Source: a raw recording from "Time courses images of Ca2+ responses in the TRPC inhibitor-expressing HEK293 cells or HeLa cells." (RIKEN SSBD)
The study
The collection belongs to a study of 1-BP, a small-molecule TRPC3/6 inhibitor applied in the bath. Fura-2 imaging of cytosolic Ca2+ was used to test it on cells transfected with TRPC3, TRPC6 or TRPC7, and on store-operated entry.

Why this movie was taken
It is the inhibitor-free (0 µM 1-BP) TRPC6 recording. Human HEK293 cells were transfected with the cation channel TRPC6 and loaded with Fura-2; which cells express it is not marked. The paper's protocol is 100 µM ATP in Ca2+-free solution, then ATP with 2 mM Ca2+, to separate store release from entry across the plasma membrane. Stimulus times for this file are unknown. Both panels show one field. Left, grey: mean fluorescence of the two excitation channels. Right: their ratio (inferred 340/380 nm), log scale from blue (low Ca2+, 0.77) through cyan, green and yellow to red (high, 4.93), brightness following dye fluorescence. 181 frames, 5 s apart, 0 to 15 min; pixel size unknown. Images were binned 2x2; the ratio was background-subtracted per frame, lightly smoothed, made from 8-bit exports and uncalibrated, so it cannot be compared between movies. Contrast is fixed. Diffuse background fluorescence may shift with bath exchange.

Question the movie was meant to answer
Does cytosolic Ca2+ change in these cells during the ATP and Ca2+ protocol without inhibitor, and if so when, in which cells and for how long?

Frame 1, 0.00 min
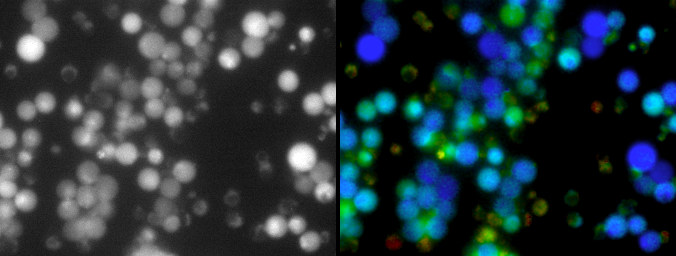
These HEK293 cells are at rest, before any visible response: most well-loaded cells have a low Fura-2 ratio, as expected when pumps in the plasma membrane and ER keep cytosolic Ca2+ far below the levels outside and in the store. Resting ratios differ between cells, and a few bright ones sit higher. That may reflect differences in Ca2+ handling, leak through overexpressed TRPC6, or overlap with out-of-focus neighbours, so ratio alone does not identify the transfected cells. The cells are round, single or in small clumps, which suggests they were recently plated and have barely spread. The small, ragged bodies with high ratios hold little dye; they are probably dead or leaky cells and fragments, where weak signal also makes the ratio unreliable.

In HEK293 cells, ATP is known to act on P2Y receptors, which drive Gq and phospholipase C. The enzyme yields IP3, which opens ER release channels, and diacylglycerol, which opens TRPC6, a nonselective cation channel. Without external Ca2+, ATP should reveal only store release; restoring Ca2+ then exposes entry through TRPC6, together with native store-operated STIM/Orai entry. With no 1-BP present, this recording shows the uninhibited response, against which block would be judged.

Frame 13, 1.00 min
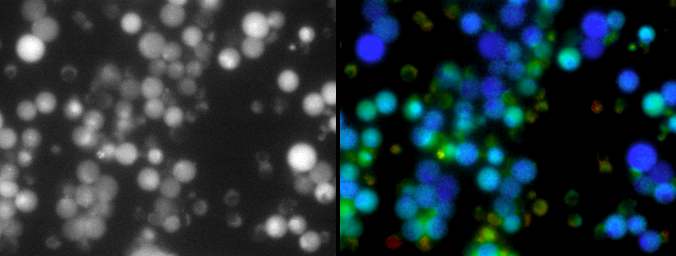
The population is still resting: most well-loaded cells keep the same low ratio, with no synchronised rise of the kind ATP-driven store release would give.

One cell in the upper group is different. Its ratio starts high and falls over roughly 40 s to the level of its neighbours while its dye fluorescence holds, so this is probably a true drop in cytosolic Ca2+. Pumps were probably clearing a spontaneous elevation that began before recording. A second raised cell, at the lower right of the central group, also eases, more slowly and only part of the way. Loss of Ca2+ entry, for instance through spontaneously active TRPC6 if external Ca2+ had just been removed, could look the same, but most cells hold steady. A cell at the right edge drifts slightly upward.

At the left edge of the large lower clump, one cell fades, its ratio turning ragged as the dye goes. Membrane rupture would explain this, though detachment is possible. A dim, high-ratio body in the central group also disappears early, probably a loosely held cell or fragment.

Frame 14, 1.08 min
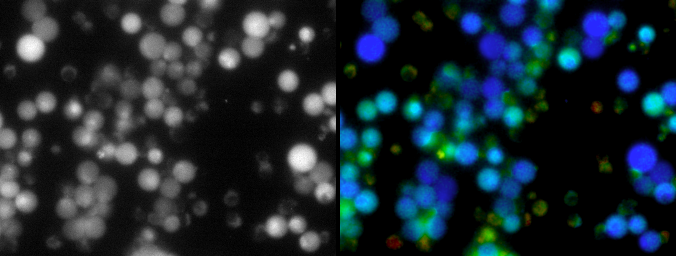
The cells' cytosolic Ca2+ has not visibly changed: well-loaded cells keep their resting ratios and positions, and the differences between them persist. What changes is their surroundings. Within one 5 s interval the diffuse fluorescence between cells falls across the whole field, and the cells dim slightly with it, as expected if they lost only that overlying haze and kept their own dye.

The bath was probably exchanged here, washing away Fura-2 that had leaked from damaged cells; a bright speck newly present in the open area could be debris carried in by the flow. A shift in stray light could also lower the background. The frames cannot show whether the new solution lacks Ca2+ or already contains ATP. If ATP has arrived, the lack of a response is not yet informative, because P2Y signalling through IP3 to store release commonly takes seconds, and mixing in the bath adds delay.

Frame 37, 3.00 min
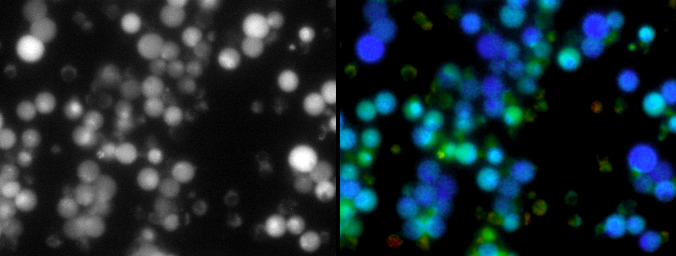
A minority of cells now raise cytosolic Ca2+ and then begin clearing it, the first multi-cell response in this recording. Scattered responders climb from about 1.25 to 1.75 min and most peak near 2.0 to 2.7 min. By 3.00 min a dim cell in the central group and one at the upper left are near rest, while the bright cell in the central chain is only partly recovered and a neighbour at the lower right of the central group stays high. A cell at the top edge is still edging upward. Dye fluorescence holds, so this is not dye loss.

These rises look like activity of individual cells rather than the main ATP response. In the TRPC3 and TRPC7 recordings of this collection, a similar fluorescence step at 1.0 min brought no Ca2+ rise, and the first response, inferred to be ATP at about 3 min, took in most cells within about half a minute. Here only about one well-loaded cell in ten responds, with staggered onsets. Spontaneous IP3-driven release from the ER, ended as pumps remove Ca2+, would fit, as would ATP leaking locally from damaged cells; a weak, uneven first exposure to ATP is not excluded. Because native P2Y receptors can raise Ca2+ in HEK293-type cells (PMC8159800), responding does not identify TRPC6 expression.

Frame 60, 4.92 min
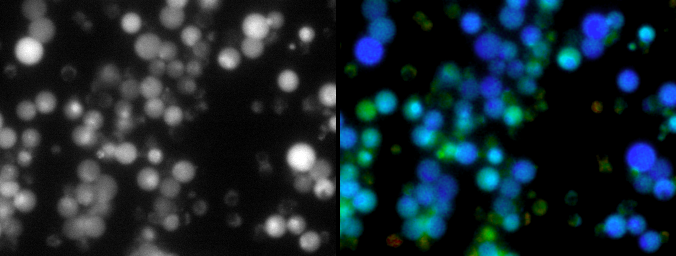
The scattered Ca2+ response continues one cell at a time. The bright cell in the central chain finishes clearing its elevation, and its neighbour at the lower right of the central group peaks again near 3.75 min, then falls slowly, still slightly raised. Two others respond late: the top-edge cell peaks near 3.75 min and is back near rest by 4.92 min, while the left cell of a pair at the left climbs to a higher peak at about 4.0 min and recovers only partly. Both keep their dye. The top-edge cell is the one that was already clearing an elevation when recording began, before the bath exchange, so its second rise is probably spontaneous, repeated release. Background fluorescence dips for a single frame at 3.17 min, perhaps a disturbance of the bath, yet most cells stay quiet, so no population-wide release or entry has appeared.

A right-edge cell does something different: from about 3.4 min it loses dye as its ratio climbs, with a third of the dye gone by 3.67 min, more than half by 4.0 min and about three quarters by 4.92 min, when it is a ghost. Its membrane probably failed, letting Fura-2 escape and Ca2+ enter. This is death rather than signalling, and the ratio of its faint remnant is unreliable.

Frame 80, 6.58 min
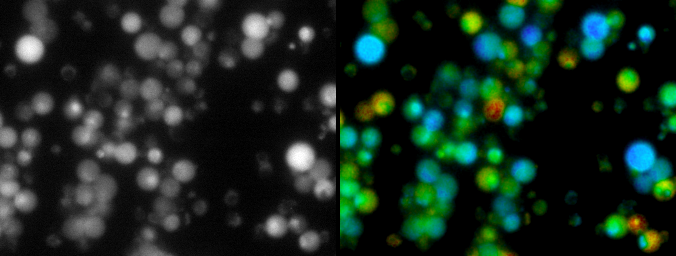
The cells now mount their first field-wide Ca2+ response, in two phases. From about 5.3 min ratios creep upward in most cells, including the brightest quiet ones, by roughly 15% at 6.4 min, while an upper-left cell climbs further ahead. Then, from 6.50 to 6.58 min, many cells begin to rise sharply together. A central cell, both cells of the left pair and several at the lower right are highest so far, while some of their neighbours have barely changed.

Such synchrony points to a solution reaching all cells, and the background also drops across the field at 6.50 min. The abruptness resembles the ATP response of the TRPC3 and TRPC7 recordings, where most cells rose within about half a minute, more than their response to restored Ca2+, which spread over more than a minute. ATP-driven store release therefore probably contributes. Entry through TRPC6 or Orai could too: the slow creep looks like the start of Ca2+ restoration in those recordings, so external Ca2+ may already be back. Uneven heights could reflect TRPC6 expression or P2Y signalling. Ca2+ binding dims Fura-2 at 380 nm, so modest dimming of responders is expected.

Three cells lose dye before the surge and probably leak: one at the left of the large lower clump from 5.5 min, then an upper-right cell and the left cell of the left pair, each losing a third or more between about 6.1 and 6.33 min. Leak may therefore inflate the ratio of that left partner.

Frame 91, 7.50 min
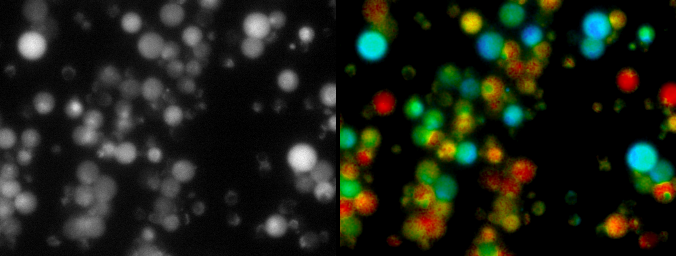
Cytosolic Ca2+ stays high instead of promptly clearing. Most of the rise is over by about 7.0 min, and the typical responder that keeps its dye still holds about nine tenths of it at 7.50 min. This persistence is compatible with continuing entry through TRPC6, Orai or both, but ATP transients in the TRPC3 and TRPC7 recordings also took about a minute to half clear, so half a minute of plateau cannot exclude store release. The right cell of the left pair and two cells near the right edge sit at the top of the displayed ratio range, where further changes cannot be seen.

Recovery is uneven: an upper cell peaks near 6.75 min and partly declines, as does a bright cell left of the central chain. The three largest, brightest cells only creep upward; perhaps their heavy Fura-2 load buffers Ca2+, they lack TRPC6, or their fluorescence is near the top of the 8-bit range.

Several strong responders lose half or more of their dye between 6.50 and 7.50 min: a central cell, one below the central group, two at the lower right and one at the left edge. The already leaking upper-right cell and left partner of the left pair fade further. Dye starts to fall within seconds of the ratio jump, so Ca2+ overload could have ruptured these cells, or a failing membrane could have admitted the Ca2+. The TRPC3 and TRPC7 recordings show almost no such loss, so this is not an inevitable result of ATP and Ca2+; these cells may be unusually fragile.

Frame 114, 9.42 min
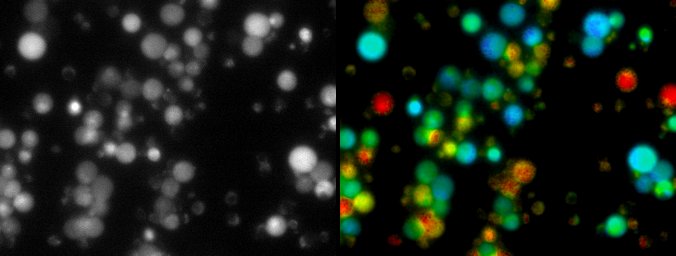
The cells are now clearing the field-wide Ca2+ rise, gradually and each at its own rate. The small cell right of the central chain is nearly back to rest by 9.42 min; the bright lower-right cell and an upper cell have lost most of their rise but stay well above rest, and a lower-left cell and much of the large lower clump recover less. These cells keep their dye, so plasma membrane and ER pumps are probably outpacing a waning Ca2+ supply. Receptor desensitisation, ATP breakdown, or inactivation of Orai or of TRPC6, whose currents are known to inactivate after activation (PMC12692586), could reduce that supply. No abrupt background step marks a washout. Several small cells, such as those beside the central chain, also become narrower, some of them brighter, which could be shrinkage or a change of focus.

The right cell of the left pair and two cells near the right edge stay near the top of the ratio range, the inward right-edge cell just beginning to ease. Because they retain dye, rupture is unlikely; strong TRPC6 entry, weak clearance or indicator saturation could hold them there, and the range itself would hide a fall from still higher values.

Only about half of the responders that kept their dye have lost half of their rise, whereas most ATP transients in the TRPC3 and TRPC7 recordings half cleared in under two minutes. Prolonged entry on top of store release would explain the slower decay, but slow clearance remains possible.

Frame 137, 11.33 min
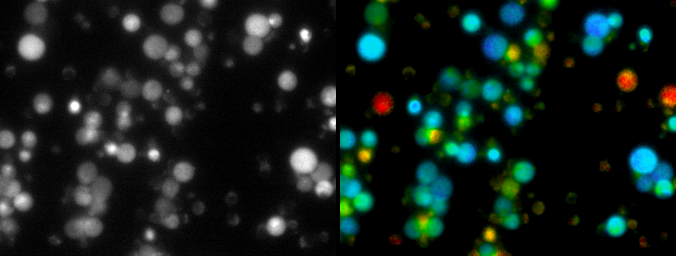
The cells keep clearing the field-wide Ca2+ rise, and slower responders now catch up. The cell at the upper right of the lower-central group held high at 9.42 min, then falls mostly between 9.75 and 11 min; a dim cell at the upper left and much of the lower clumps follow. The large bright cells also ease down, so their slow upward creep was probably a small, reversible version of the same response. The cells keep their dye, so pumping against a shrinking Ca2+ supply remains the best explanation.

The right cell of the left pair stays near the top of the ratio range. Of the two near the right edge, the inward one has been easing since about 9.3 min and the edge cell since about 10.3 min, which suggests delayed clearance rather than permanent Ca2+ overload; near-saturated Fura-2, or the top of the displayed range, could have hidden an earlier decline.

Against this trend, a well-loaded cell in the upper group raises its ratio from about 10 min to a peak near 10.9 min, a dimmer central cell rises a little, and a cell beside the large bright upper-right one rises briefly. The dimmer central cell also gave one of the scattered rises near 2 min, so it can signal repeatedly without a field-wide event. These are probably spontaneous or delayed release, not a new bath stimulus.

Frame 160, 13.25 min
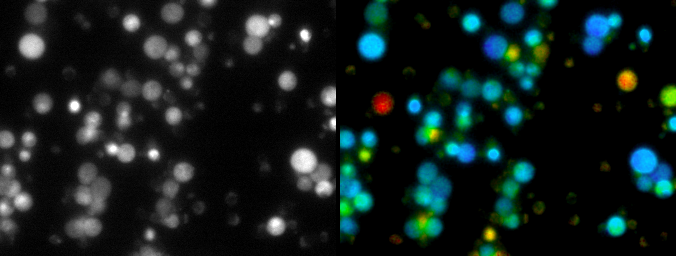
The cells continue to clear Ca2+, and one of the strongest holdouts now recovers. The right-edge cell declines slowly until about 12.3 min, then faster, reaching an intermediate ratio by 13.25 min while keeping its dye. This shape fits Fura-2 leaving saturation: near the top of its range, a large fall in Ca2+ barely moves the ratio. A late drop in entry through TRPC6 or Orai could also speed it. Its inward neighbour eases only slightly, and the right cell of the left pair stays near its peak, almost seven minutes after the surge.

A small cell at the left falls steadily, and a dim cell in the lower-central group nears its neighbours. The well-loaded upper-group cell and dimmer central cell that rose late also come down, consistent with brief, cell-autonomous release rather than a new stimulus.

With no new synchronised rise, pumps probably still outpace a waning supply in most cells; the cause of that waning remains unresolved.

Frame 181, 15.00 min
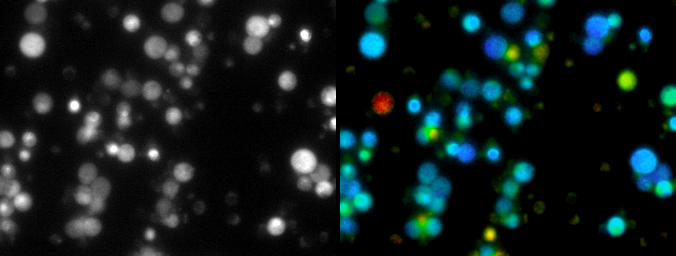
The cells end the recording still clearing Ca2+, and another holdout now recovers. The inward neighbour of the right-edge cell eases slowly at first, then falls to an intermediate ratio by 15.00 min while keeping its dye. It repeats the edge cell's delayed decline, which again fits Fura-2 leaving saturation or a late drop in Ca2+ entry. The edge cell and the small cell at the left keep falling toward the low ratios of most cells. The right cell of the left pair stays near its peak, over eight minutes after the surge. Two small cells in the upper group and one at the bottom edge also keep more than half of their rise, although the bottom one was already raised before the surge. Retained dye argues against rupture in these cells, but persistent TRPC6 entry and failed clearance cannot be separated.

The small cell beside the bright upper-right cell rises by 14.17 min and largely recovers by 15.00 min, and the bright lower-right cell shows a weaker transient. Both look like isolated release or brief entry, so Ca2+ signalling remains possible, without a new field-wide stimulus.

Without inhibitor, these cells therefore gave one synchronised, mostly reversible rise. Its timing alone cannot apportion store release, TRPC6 and Orai.

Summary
HEK293 cells hold cytosolic Ca2+ low by pumping it out or into the ER. ATP can raise it through P2Y receptors: IP3 releases stored Ca2+, while diacylglycerol opens TRPC6 and store emptying opens Orai. Most cells rested until a probable bath exchange at 1.08 min. A minority then gave staggered, mostly reversible rises (about 1.25 to 4.9 min), probably spontaneous: one of these cells had also been raised before the exchange. From about 5.3 min Ca2+ crept up in most cells, then surged together from 6.50 min, with most of the rise over by about 7.0 min. The abrupt onset resembles the ATP response in the TRPC3 and TRPC7 recordings, while the decay is slower than theirs, so store release with added entry is a reasonable reading, not a proven one. Several strong responders lost their dye, probably by rupture. Most survivors cleared Ca2+ over minutes as pumps overtook a waning supply. Two right-edge holdouts recovered late, one cell stayed near its peak to 15.00 min, three smaller cells kept more than half of their rise, and some bright cells ended slightly above their starting ratios.

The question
The movie answers partly. Cytosolic Ca2+ does change without 1-BP: about one well-loaded cell in ten responds by 3.00 min, and about four in five rise at least 1.5-fold in the synchronised response that starts at 6.50 min, with very uneven heights. Among responders that kept their dye, about half had lost half of their rise by 9.42 min and four fifths by 11.33 min; the right-edge pair fell mainly between about 12 and 15 min, and the right cell of the left pair not by 15.00 min. Only one field-wide response appears, where the TRPC3 and TRPC7 recordings show two, so the expected separation of release from entry is missing here. Without stimulus times, a TRPC6 marker, untransfected cells or calibration, the rise cannot be assigned to ATP, store release, TRPC6 or Orai. Cell death, possible dye saturation and the top of the ratio scale also limit judgements of size and duration. This movie alone cannot show what 1-BP blocks.

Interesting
1. Several strong responders, including a central cell and two at the lower right bright at 6.58 min, are gone or nearly so by 11.33 min. Over the movie 12 of 67 well-loaded cells lose more than half of their dye, some before the surge, against 2 of 64 and 0 of 54 in the TRPC3 and TRPC7 recordings. Ca2+ overload through TRPC6 may kill them, failing membranes may have admitted the Ca2+, or this dish was simply less healthy. I am sure of the loss, not its cause. Test with a TRPC6 tag, a membrane-impermeant death dye and 1-BP.

2. Some small cells, such as those beside the central chain, look more compact by 11.33 min, and some look brighter. Ca2+-activated K+ and Cl− efflux could shrink them, or early death could. Weak responders also narrow, though usually less, so a focus change or a general loss of volume is a serious alternative. Confidence in the cause is low. Test with confocal volume imaging and channel blockers.

3. The three brightest, largest cells rise only slightly, about 1.4- to 1.7-fold. Across all well-loaded cells, however, brightness does not predict the size of the rise: other bright cells climb four- to fivefold, and some dim ones barely respond. A heavy Fura-2 load may buffer Ca2+ in the three, they may lack TRPC6, or fluorescence near the top of the 8-bit range may compress their ratio. Test by varying dye load and exposure in cells carrying tagged TRPC6.

